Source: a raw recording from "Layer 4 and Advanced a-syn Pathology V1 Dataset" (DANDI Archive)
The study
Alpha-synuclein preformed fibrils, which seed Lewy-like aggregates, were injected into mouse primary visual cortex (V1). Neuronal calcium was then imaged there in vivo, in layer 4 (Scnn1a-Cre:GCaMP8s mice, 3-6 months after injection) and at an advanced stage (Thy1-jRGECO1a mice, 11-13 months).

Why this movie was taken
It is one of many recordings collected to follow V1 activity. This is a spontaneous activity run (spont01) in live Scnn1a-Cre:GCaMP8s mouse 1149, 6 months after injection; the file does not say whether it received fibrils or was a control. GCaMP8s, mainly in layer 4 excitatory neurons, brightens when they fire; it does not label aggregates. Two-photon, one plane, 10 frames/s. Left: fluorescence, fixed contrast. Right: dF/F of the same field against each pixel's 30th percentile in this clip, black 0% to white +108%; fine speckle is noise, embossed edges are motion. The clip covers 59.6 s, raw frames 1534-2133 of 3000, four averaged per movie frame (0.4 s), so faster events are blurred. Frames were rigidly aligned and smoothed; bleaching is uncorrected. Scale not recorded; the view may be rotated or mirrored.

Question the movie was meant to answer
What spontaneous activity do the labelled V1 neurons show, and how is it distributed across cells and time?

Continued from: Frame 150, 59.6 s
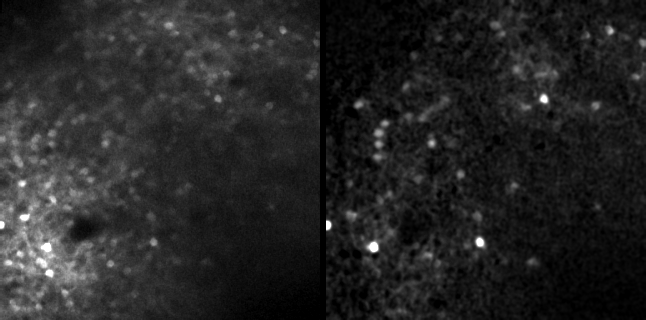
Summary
Layer 4 excitatory neurons receive thalamic input, excite one another and drive layer 2/3, under local inhibition. Their spikes admit calcium, which GCaMP8s reports. Over this minute, small and changing sets of neurons became active with mostly staggered onsets. Activity was scattered at 0 s, gathered in the cluster by 5.2 s, moved into the upper field from about 14 to 16.4 s, then returned to the cluster and vessel-side tissue by 20.8 s, with the most cells active at about 22.4 s. An elongated cluster neuron, active at the start, stayed elevated from about 8 s until it faded after 30.4 s, probably through repeated spiking. Neighbours at the cluster's top became active together from about 35 to 38 s, and a belt beyond them near 42.6 s, before the quietest state, at 47.6 to 48.0 s. Local recruitment resumed by 49.6 s. From 57.2 s, a lower-cluster neuron stayed strong while the upper field was recruited. The diffuse signal repeatedly fell by about 20% within seconds, near 6.6, 26.4, 34.8, 39.6, 47.6 and 52.8 s, in dim and bright tissue alike, while the cells stayed sharp. This fits shared lulls in neuropil activity better than movement through focus, although a change in collected light is not excluded.

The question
The movie answers this partly. Spontaneous activity is sparse, cell-specific and staggered, with signals lasting from about a second to over 20 s. Of about 175 somata that could be followed, around 30 at most stood clearly above their surroundings at once, and none at 47.6 to 48.0 s. Activity occurs in both cluster and upper field, not only in the brightest cells. Turnover is clear across 0.0, 12.8, 20.8, 40.4 and 59.6 s, and loose local grouping shows at 5.2, 16.4, 35.6, 42.8 and 49.2 s. No field-wide burst of somata is seen; what the whole field shares is the rise and fall of diffuse signal. Firing rates, fast synchrony and the true fraction of active cells remain unresolved, because frames are averaged, the strongest signals reach the display limit and labelling is uneven. The frames also cannot show any effect of fibrils.

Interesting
Neighbouring somata at the cluster's top are raised at 35 to 40 s and again, in largely the same places, from 49 to 59.6 s. After subtraction of the surrounding signal, two of them still rise and fall together (correlation about 0.75 over the last 30 s). They may form a recurring ensemble with shared input. Confidence is moderate, because slow focus drift could expose them together. Correlations across all 3000 frames, compared with shuffled data and axial-motion estimates, would test this.

The elongated neuron's roughly 23 s of elevated signal could be sustained firing or slow calcium clearance. Its rises and falls within that time favour repeated firing. The long elevation is fairly certain, its cause is not. Simultaneous cell-attached recording and GCaMP8s imaging would separate these, and pooled recordings with known treatment could show whether plateaus relate to fibrils.

The field-wide dips also occur in another run from this mouse and in two other mice of the study, whose treatment is likewise unknown. Neuropil in V1 is known to fluctuate coherently over at least 200 micrometres in layer 2/3 [PMC5519560], and blood-volume effects measured with plain GFP averaged only about 1% at the onset of running [PMC12119086], so a neural lull is plausible. Confidence is moderate. Recording pupil and running, with an inactive fluorophore as control, would test it. Lower-cluster somata that look dark at 0.0 and 12.8 s are a side effect of the opposite phase: they sit near their own baselines while the neuropil is about 20% above its own, so they give no evidence of paused firing.

